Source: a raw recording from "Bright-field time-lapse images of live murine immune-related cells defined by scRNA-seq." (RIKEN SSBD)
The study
Single live mouse cells were filmed in bright field, then isolated by an automated cell picker and profiled by single-cell RNA sequencing, which gave each cell its type. One set covers three cell lines (T cell, leukemia, hematopoietic progenitor); the other covers primary peripheral blood mononuclear cells (CD4+ T, CD8+ T and B cells).

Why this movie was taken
It is one recording of many in the primary blood set, made to pair label-free images of a cell with its sequencing-defined type. It was not chosen for any event. The cell is a primary B cell; any other cell in view is of unknown type. No treatment or control is recorded; medium, temperature and substrate are unknown. Single greyscale panel, one focal plane, Nikon Ti2-E inverted microscope, 20x objective. Brightness is optical contrast and depends on focus; there is no reporter. 30 frames, 1 min apart, 0 to 29 min. The field is 32 x 32 µm, enlarged 4x to 0.08 µm per pixel, with fixed contrast and no averaging or dropped frames. The crop appears to be re-centred on the cell in each frame (inferred), so travel across the dish cannot be read.

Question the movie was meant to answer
What do the outline, size, internal texture and optical contrast of this B cell look like over 29 min, and do they change?

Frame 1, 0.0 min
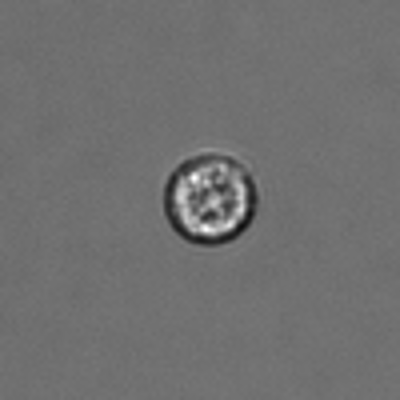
A single primary mouse B cell sits alone, about 7.4 µm across, closer to a small, resting lymphocyte than to an enlarged, activated blast. Mouse blood B cells average about 133 fL in other work (PMC5532204), a sphere of about 6.3 µm, so this one is towards the larger end, although the bright-field edge can overstate its width. In such cells a nucleus packed with condensed chromatin fills most of the volume, leaving a thin shell of cytoplasm with a few mitochondria and other organelles. Beneath the membrane, an actomyosin cortex keeps a suspended cell round by tension, while ion pumps and channels hold its volume steady. On contact with antigen, chemokine or an adhesive surface, B cells can break that symmetry, extending protrusions, polarising and crawling.

This B cell is now unpolarised: its outline is smooth and almost circular, with no lamellipodium, trailing uropod or bleb, so the cortex is probably under even tension and the membrane intact. The mottled interior probably combines chromatin clumps with overlying organelles, but unlabelled bright field at one focal plane cannot assign individual spots, and the rim's contrast comes from refraction at the cell edge, not from membrane thickness.

With no stimulus recorded, the movie asks whether this cell holds its shape, volume and internal texture over 29 min, or instead begins to spread, polarise or deteriorate. The B-cell identity comes from sequencing, not from this appearance.

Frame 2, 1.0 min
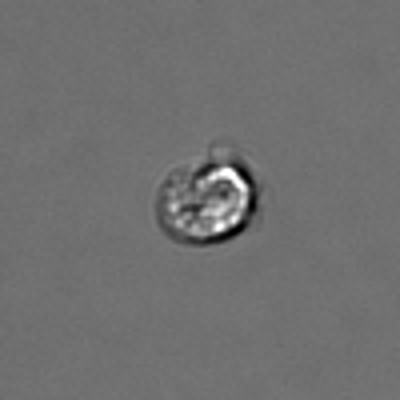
The B cell has broken its symmetry within a minute, which suggests its cortex is now pulling unevenly. The body has lengthened from a circle to an oval of roughly 8 by 6.5 µm. One side keeps a strongly refracting, rounded edge, while the other is fainter and granular, with a sharp indentation between them. A pale, nearly featureless protrusion about 2 µm wide stands out beside that indentation, and a faint, ragged fringe lies just outside the rounded edge, so the membrane is probably disturbed at more than one place.

Myosin II squeezing part of the cortex could push cytoplasm into a bleb where membrane detaches from actin; an actin-driven protrusion is the alternative, and one frame cannot separate them. The fringe could be a thin ruffle or membrane lying out of focus. The rounded side probably holds most of the nucleus, with organelle-rich cytoplasm displaced to the granular side, although a tilt or height change could add to the contrast difference.

This could be early polarisation for crawling or the start of injury-related blebbing. The body has not clearly swollen or collapsed, so death is not established, and no direction of travel can be read.

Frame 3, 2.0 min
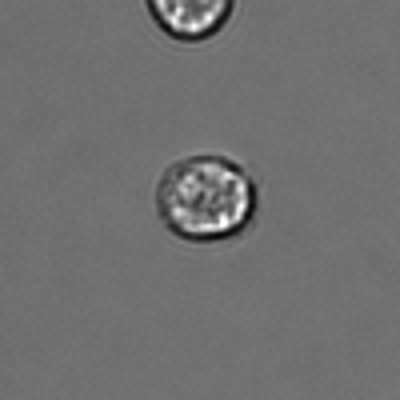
The B cell has pulled itself back toward a compact shape, so the distortion at 1 min was largely reversible. The protrusion and indentation are both gone, and the outline is an oval of about 8 by 7 µm. The recovery is not complete: a sharp step interrupts the rim roughly 3 µm from where the protrusion stood, and a faint fringe still lies outside the strongly refracting edge, so part of the cortex or membrane is probably still folded or ruffled. In other cells a bleb expands for 10–30 s and is then drawn in over 1–2 min as actin reassembles beneath its membrane and myosin contracts it (PMC4632591). That timing fits here, but a retracting actin-driven protrusion, or a cell that rolled and hid it from this focal plane, would look similar.

Some asymmetry remains: one side still has a fainter, granular margin opposite the strongly refracting edge, probably organelle-rich cytoplasm beside the nucleus. The recovery, without clear swelling or shrinkage, weakens the injury reading but does not exclude it.

A second round cell of unknown type now lies about 9 µm away, not touching. One of the two cells moved relative to the other, by crawling or drift, so contact does not explain the recovery.

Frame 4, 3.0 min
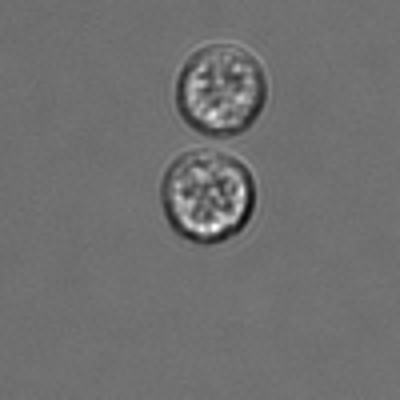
The B cell has finished rounding up, probably because cortical tension has evened out again. Its oval of about 8 by 7 µm is now a near-circle of about 7.6 µm, with no bleb or lamellipodium. That small change does not establish swelling, and the continued recovery further weakens the injury reading.

The internal mottling has rearranged, and the faint margin now faces the neighbour. The whole cell may have rolled, or its organelles may have shifted. However, the neighbour's rim is also weakest on its corresponding side, so some of this asymmetry is probably optical, and my earlier reading of it as organelle-rich cytoplasm needs more caution.

The two cells have closed from about 9 µm apart to about 1 µm, without visible contact. In other settings, lymphocytes can crawl at several µm per minute, but both cells are round and lack a leading edge or uropod. Drift or rolling on weak adhesion therefore seems likelier than chemotaxis, although a brief crawl between frames could be missed.

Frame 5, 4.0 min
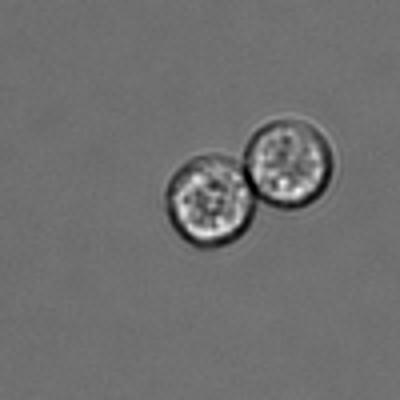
The B cell and its neighbour have now come into apparent contact, yet neither has reorganised around the other. Their centres are about 7 µm apart, roughly one cell diameter, and their rims merge along a short, strongly refracting edge. That edge may be a small adhesion patch or simply two curved margins overlapping. Both cells stay round, with no spreading contact, leading edge or uropod, so this is not evidence of an immune synapse. Weak adhesion or chance collision is likelier.

The neighbour shifted about 7.4 µm relative to the B cell in a minute, approaching while swinging about 60° around it. Drift or rolling probably explains this, though unseen crawling by either cell remains possible. The B cell's mottling rearranged again without clear volume change, consistent with rotation, organelle movement or a focus shift.

Its faint margin did not follow the neighbour, and both cells are faintest on roughly the same side. This strengthens the optical explanation and weakens my earlier organelle-rich cytoplasm reading.

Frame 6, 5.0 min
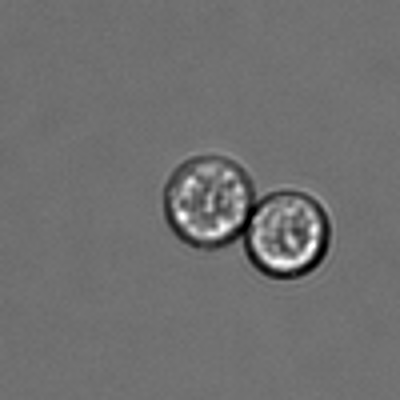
The neighbour has carried on around the B cell in the same direction as in the previous minute, while the two cells still touch or nearly touch. It swung roughly 50° further, their centres remain about 7 µm apart, and their rims still merge along a short edge. The neighbour moved about 5.4 µm relative to the B cell, continuing the course on which it arrived. A cell drifting past and brushing the B cell would look like this, so weak adhesion is possible but no likelier than a glancing collision, and the pair could have separated and met again between frames. Active crawling also remains possible, but neither shows a leading edge or uropod.

The B cell did not turn with its neighbour: its interior pattern kept nearly the same orientation, or turned about 10° the other way. The neighbour therefore probably slid or rolled over the B cell's surface instead of the pair turning as one body.

The contact has not visibly widened or flattened, so there is still no evidence of an immune synapse. The B cell remains round at about 7.5 µm, suggesting that its cortical tension and volume are holding. The fainter margins kept roughly the same orientation despite the swing, further supporting an optical cause.

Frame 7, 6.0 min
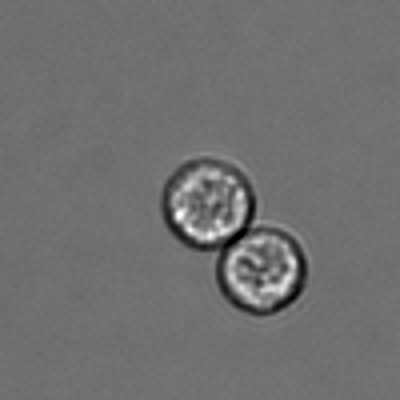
The B cell and its neighbour have probably remained weakly attached while the neighbour rolled or slid around the B cell's surface. The neighbour swung another 30° or so, less than in the last two intervals, yet the centres stay about 7 µm apart and the rims still merge along an edge of roughly 2 µm. A bright spot near the B cell's margin, on the side away from the neighbour, stayed nearly in place. If it is the same structure, the B cell did not turn with the pair, so the contact shifted along its membrane. Short-lived bonds that break and re-form could allow this, but so could brief separation between frames.

The neighbour's internal pattern changed more than the B cell's, which fits the neighbour rolling, though focus may contribute. The B cell remains round at about 7.5 µm, and the contact has not clearly widened, so neither synapse formation nor volume change is evident.

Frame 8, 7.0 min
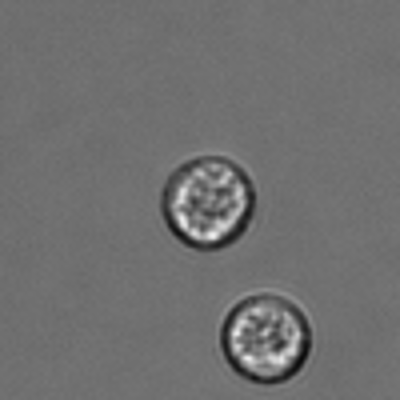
The B cell and its neighbour have come apart within a minute, so whatever held them was reversible. Their centres have moved from about 7 to 12 µm apart, leaving a gap of roughly 4.5 µm with no visible membrane tether. Contact was seen only from 4 to 6 min, whereas antigen-specific B cells and helper T cells form contacts lasting tens of minutes to hours (PMC8528402), and neither cell spread on the other. The neighbour left on the far side from where it arrived, having passed around the B cell in one direction and slowed only while following its curve at 6 min. A few weak bonds that failed under drift would explain this, but the cells may only have brushed past each other, so my preference for adhesion at 6 min is less secure. Active crawling is also possible, though both cells are round, with no uropod or leading edge.

The B cell's rim looks slightly straighter near the former contact, perhaps a cortex still relaxing, but this is close to the frame-to-frame variation. It otherwise remains about 7.5 µm across, with no bleb or swelling, so the encounter left no clear change in shape or volume.

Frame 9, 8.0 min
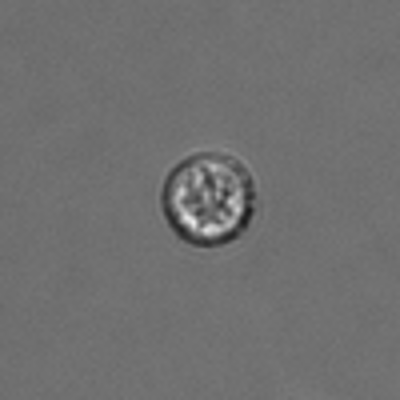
The B cell and its neighbour have separated completely. The neighbour has left the field, which requires at least about 8 µm of relative movement in a minute. That is similar to its fastest earlier shift and fits drift of a cell no longer held by adhesion, though crawling between frames remains possible.

The B cell's surface has changed locally. Over roughly a third of its circumference, the smooth rim is now broken into fine, uneven segments about 1 µm or less long, while the rest stays smooth. Small membrane folds, microvilli or tiny blebs, made where the actin cortex is remodelling, could do this, and so could organelles lying against the membrane. Rolling may instead have brought an already rough patch into focus. The granular margin at 1 min looked somewhat similar, so a persistent surface or cytoplasmic feature regains some support over a purely optical cause.

The body stays round at about 7.5 µm, without swelling or a leading edge, so neither injury nor polarisation is established.

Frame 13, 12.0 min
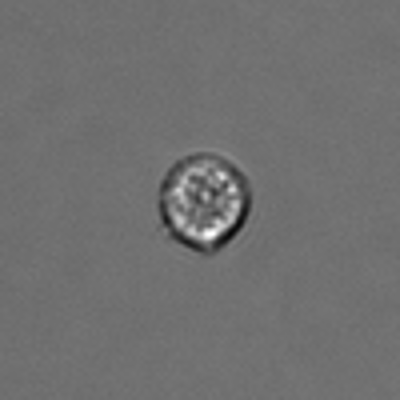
The B cell has broken symmetry again, this time by drawing its cortex into a point. It stayed round and largely smooth through 9 and 10 min, then at 11 min showed a faint protrusion about 1 µm across. By 12 min a tapered tip stands about 30° around the margin from there, and the cell measures roughly 8.3 by 7.3 µm. A tiny bump also sits on the rim about 20° to the other side of the 11 min site. It may be the remnant of the first protrusion, which would make the tip a second structure, although rotation could have carried either one round. A short break farther along that flank shows that the disturbance is not confined to the tip.

The nearly straight flanks meeting at the tip argue against a simple pressure-driven bleb, which is usually rounded. Bundled actin pushing outward, or a small adhesion to the dish holding one spot while the cortex pulls, would fit better. A nascent uropod is possible, but no leading edge opposes it.

The rough margin seen at 8 min was gone by 9, so it was a brief surface change or rolled out of view. A second distortion without clear swelling or collapse suggests an intermittently active cortex rather than progressive injury, though whether the tip retracts remains open.

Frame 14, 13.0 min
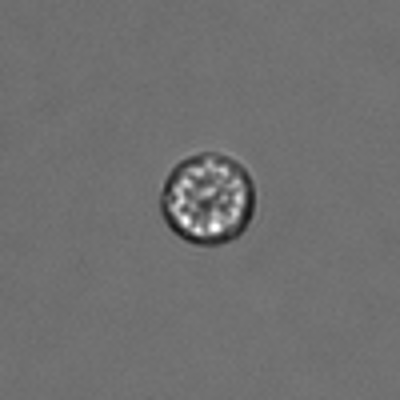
The B cell has lost its point and rounded up within a minute, so this second distortion was as reversible as the first. The tapered tip and straight flanks are gone, and the outline is again a circle of about 7.5 µm, which suggests cortical tension has largely evened out. Actin in the tip may have disassembled while myosin II drew the membrane back, or a small adhesion to the dish may have let go and allowed the cortex to recoil. The rim is not wholly restored, because a short break of about 0.6 µm remains on the flank where one stood at 12 min. A shallow membrane fold or an organelle against the cortex could cause it.

A tip that lasts so briefly makes a nascent uropod less likely, since polarised lymphocytes usually keep one for minutes while crawling. The tip could instead have rolled out of the focal plane. A bright spot remains just inside the margin where it stood, which favours retraction if it is the same structure, but the rest of the mottling has rearranged, so rotation or a focus shift is not excluded.

Recovery of the shape without clear swelling or blebbing further weakens progressive injury.

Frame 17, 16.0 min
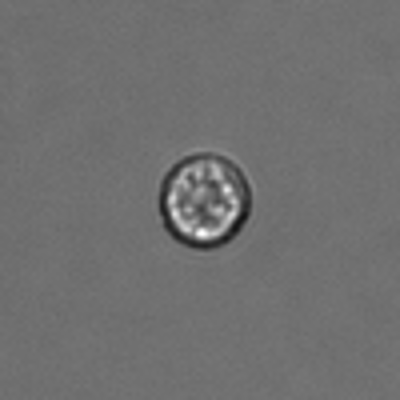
The B cell distorted its cortex a third time and recovered again within a minute. At 14 min a narrow finger, about 1 µm long and under 1 µm wide, breaks through the rim, and a faint, low bulge lies along the margin beside it. The finger stands where the tapered tip was at 12 min, and the bulge where the tiny bump was, each to within a few degrees. Both are gone by 15 min, and the cell stays smooth at 16 min.

A small bleb forced through a weak spot in the cortex could look like this, with the pale interior running into it as cytoplasm. A short actin-supported protrusion is equally possible, since the finger is near the resolution limit. The repeat at the same two places suggests patches of cortex that stayed unstable, or spots held to the dish, although the cell may have turned between frames. From 14 to 15 min much of the interior pattern seems to persist with a turn of only about 10°, so the finger more probably retracted than rolled out of view.

Distortions that come and go, with diameter steady at about 7.4 to 7.7 µm, suggest intermittent cortical activity rather than stable polarity or progressive injury. The remaining changes in the mottling fit a small tilt, organelle movement or focus.

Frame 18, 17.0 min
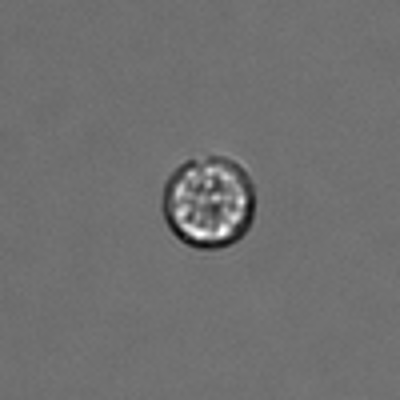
The B cell's cortex is disturbed a fourth time, now in one very small patch. The smooth rim of 16 min is interrupted for a little under 1 µm, with its two ends slightly out of line and a shallow notch between them. No finger or rounded bulge projects from it, unlike at 14 min.

Local actomyosin pulling could fold the membrane inward here. A tiny bleb or protrusion pointing toward or away from the dish could also spoil the edge's refraction without showing in profile. This side of the rim was already the fainter one at 16 min, so focus may exaggerate the gap.

A lasting hole in the membrane is unlikely, because the cell keeps its strong contrast and measures about 7.5 µm, with no swelling or collapse. The rest of the outline stays round, so the disturbance is local and not polarisation. The mottling has rearranged again, so I cannot tell whether this is the patch that protruded at 14 min.

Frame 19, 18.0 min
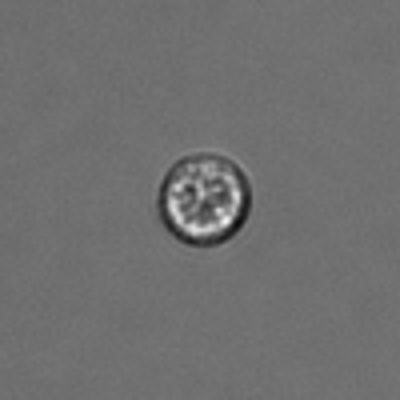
The B cell has closed the break in its rim within a minute, so this fourth disturbance was reversible too. A continuous, smooth margin now runs past the former notch, and the cell still measures about 7.5 µm. Relaxing actomyosin could have let an inward fold flatten out, or a tiny bleb pointing toward or away from the dish could have been drawn back. Rotation may also have carried the patch out of the focal plane. The intact rim and steady size further weaken a lasting membrane hole.

Beneath the restored margin, a fainter, granular cap about 1 µm deep now separates the rim from the brighter interior. This is probably cytoplasm with organelles, exposed as the nucleus shifted or the cell turned, and it may include material that refilled the notch. However, the rim is also faintest there, as it was at 16 and 17 min, so focus or tilt could produce part of it. No leading edge or uropod accompanies the cap, so it does not establish polarity.

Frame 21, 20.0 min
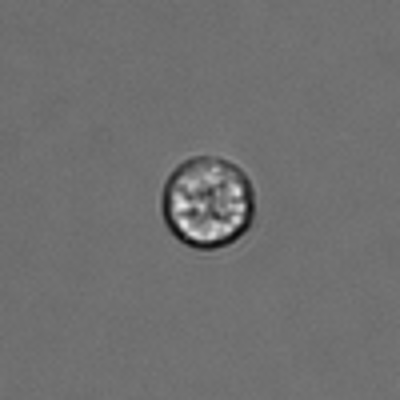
The B cell has kept its cortex quiet for two minutes, with no new bleb, finger or notch after the break that closed by 18 min. Its outline stays smooth and nearly circular at 7.4 to 7.5 µm, unchanged from 18 min, so there is no sign of water loss or gain. The rim is crisper, which a small focus shift would explain.

The interior is less still. The dark clumps and bright patches rearrange at both 19 and 20 min, too completely to follow any one of them. Rolling of a weakly attached cell would do this without any work by the cortex, although organelle movement or focus could contribute.

The granular cap of 18 min was broken up by bright spots at 19 min and looks grey again at 20 min, while the rim has stayed faintest on that side throughout. A fixed rim asymmetry over a changing interior points to optics, so my reading of the cap as probable organelle-rich cytoplasm was too strong.

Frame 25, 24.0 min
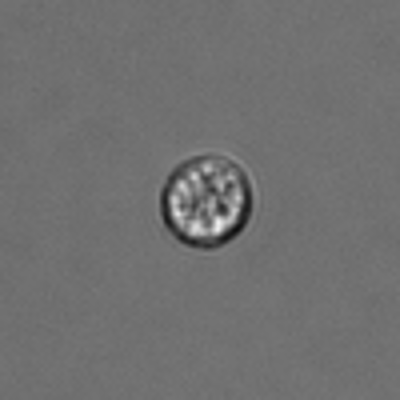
The B cell has kept its cortex mostly quiet and its volume steady, with only slight disturbances that resolve. At 21 min the body is marginally oval, about 7.7 by 7.3 µm, with one flatter flank leading to a blunt, faint end. It is rounder again by 22 min, so any uneven cortical pull was weak, and a tilt could look similar.

At 22 and 23 min the rim fades along a short stretch about 90° from its usual faint side, then sharpens by 24 min. This could be shallow membrane ruffling or a low bleb, although nothing clearly projects. Because this stretch does not match the usual faint side, the fixed optical asymmetry alone does not explain it.

A dark, curved line near the centre appears at 22 and 23 min in a similar place, and the rest of the interior fits a turn of only about 10°. If it is one structure, perhaps a chromatin boundary or nuclear fold, the cell barely rolled in that minute. By 24 min the pattern has changed again, and part of it fits a turn of about 45° in the plane of the dish, so rolling may have resumed. At about 7.4 to 7.5 µm, the cell shows no swelling, collapse or stable polarity.

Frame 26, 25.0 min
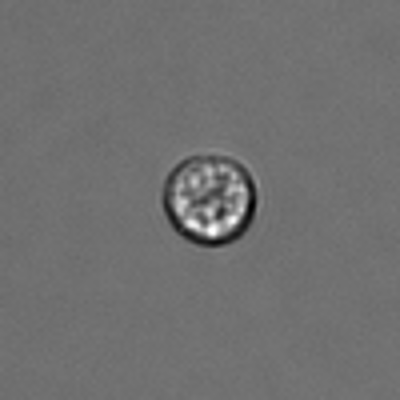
The B cell has held its shape and volume through another minute, with its cortex probably under nearly even tension. It remains round at about 7.4 to 7.5 µm, with no protrusion, uropod or leading edge.

One tiny, pale break now crosses the strongly refracting part of the rim, away from the usual faint side. It is only about 0.3 µm wide, below what this objective can properly resolve. A small membrane fold or an organelle pressed against the cortex could cause it. It is much smaller than the 17 min notch, and nothing bulges out or visibly leaks, so it is weak evidence for a fifth disturbance.

The interior has turned as a whole by about 25° in the plane of the dish. An off-centre dark clump has moved about 0.6 µm around the centre, and the bright patches beside it have moved with it, so their spacing is kept. The B cell, or at least its nucleus, therefore probably rotated as one body, as expected for a round, weakly held cell. The dark oblique band that now crosses the centre is newer, so a small tilt, focus shift or internal movement probably adds to the turn.

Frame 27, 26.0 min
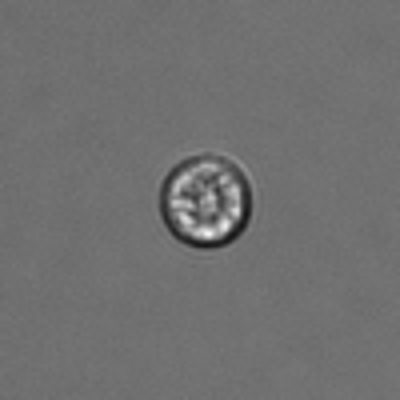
The B cell has closed the tiny break in its rim and kept its shape and volume, so its cortex is probably again under nearly even tension. A continuous margin now runs past the break, and the cell measures about 7.4 by 7.6 µm, with no bleb, uropod or leading edge. A small membrane fold could have flattened out, but the whole rim is also softer and more uniform, so a focus shift may simply have hidden the break. It should not count as a fifth cortical disturbance.

The interior now shows a darker, mottled centre partly ringed by brighter patches, and a pale bar about 2 µm long reaches inward from one side. The centre may be condensed chromatin with organelles around it, but a changed focal plane could produce the same pattern. Unlike in the previous minute, no turn within the plane carries the earlier pattern onto this one. Bright patches still line the strongly refracting side, but they do so in most frames and may be partly optical, so they do not show that the cell kept its orientation. A roll out of the plane, internal movement or focus are all possible.

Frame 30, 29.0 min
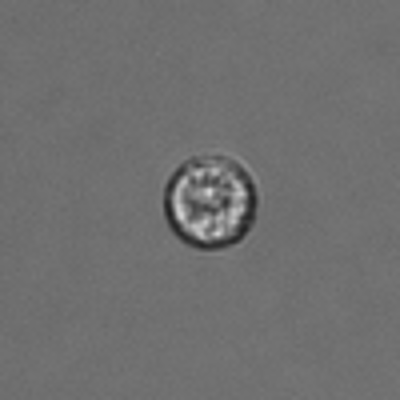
The B cell ends the recording with its volume steady and its cortex still slightly restless. At 27 min a small notch, about 0.7 µm long, breaks the strongly refracting side of the rim, and the flank beside it is a little straighter. The rim is continuous there at 28 min, but a weaker irregularity lies in nearly the same place at 29 min. One patch of cortex may be folding or blebbing slightly and relaxing, or a fixed fold may be tilting in and out of focus.

The usual faint side becomes broken and granular at 28 min, and a thin grey band lies beneath it at 29 min, rather like the 18 min cap. Cytoplasm with organelles or membrane ruffling could produce it, though focus exaggerates this side. The interior still rearranges too fully to track.

Over 29 min the cell distorted briefly and recovered repeatedly, ending at about 7.5 µm without spreading, lasting polarity, swelling or collapse. That favours an intact, largely unpolarised lymphocyte over progressive injury, though shape alone cannot prove viability.

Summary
A resting B cell is a small sphere. Its actomyosin cortex holds a rounded shape around a nucleus that fills most of the cell, while ion transport sets its volume. Local changes in cortical tension or membrane attachment can raise blebs, fingers or folds, which actin reassembly and myosin II can draw back. This is known from other cells and was not measured here.

This B cell began round, became an oval of about 8 by 6.5 µm with a protrusion at 1 min, and had rounded up by 3 min. A neighbour of unknown type passed around it in one direction, touching it from 4 to 6 min, and was apart at 7 min, without a spreading contact. The cell formed a tapered tip at 12 min, a finger at the same place at 14 min and a notch at 17 min, each gone a minute later. Weaker rim changes appeared at 8, 12–13, 21–23 and 27–29 min. It ended round, probably intact and largely unpolarised, although shape cannot prove viability.

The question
The movie answers the question partly. Outline and size are clear: the B cell is mostly a smooth circle with a mean diameter of about 7.4–7.6 µm (0, 20, 29 min), with brief distortions at 1, 12, 14 and 17 min and no lasting growth, shrinkage or spreading. Volume stability is inferred from diameter, since cell height is unseen. The internal mottling changes in most frames. From 24 to 25 min it turned as a whole by about 25°, but elsewhere rotation, organelle movement and focus mostly cannot be separated. Rim contrast also varies, and its recurring faint side is probably partly optical. The record assumes that the re-centred crop followed the same cell through the contact at 4–6 min. One cell cannot define B cells generally: of three other B cells in the set, one stayed almost smooth and two also changed shape.

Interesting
First, the cortex distorts and recovers within a minute or two, and the 12 and 14 min protrusions rose at the same place. This could be spontaneous actomyosin activity, a recurring adhesion to the dish or a response to handling. Human B-cell lines also form lamellipodia in suspension without stimulation (PMC8675194). I am fairly sure of the 1, 12 and 14 min changes, but not of their mechanism. Imaging actin and membrane every second, with and without a myosin II inhibitor, would separate blebs from actin protrusions.

Second, the neighbour followed the B cell's curve from 4 to 6 min, slowed at 6 min, then left on the far side from where it arrived. Weak, reversible adhesion could do this, but I have low to moderate confidence because a cell drifting past could too. Faster imaging, flow control, cell-type labels and integrin blockade would test it.

Third, the interior rearranged while the outline stayed round. The 25° turn at 24–25 min makes rotation of the cell, or at least its nucleus, likely for that minute; for the fuller changes, such as 19–20 min, my confidence is low. Nuclear and mitochondrial labels in fast z-stacks would show whether structures turn together or move independently.

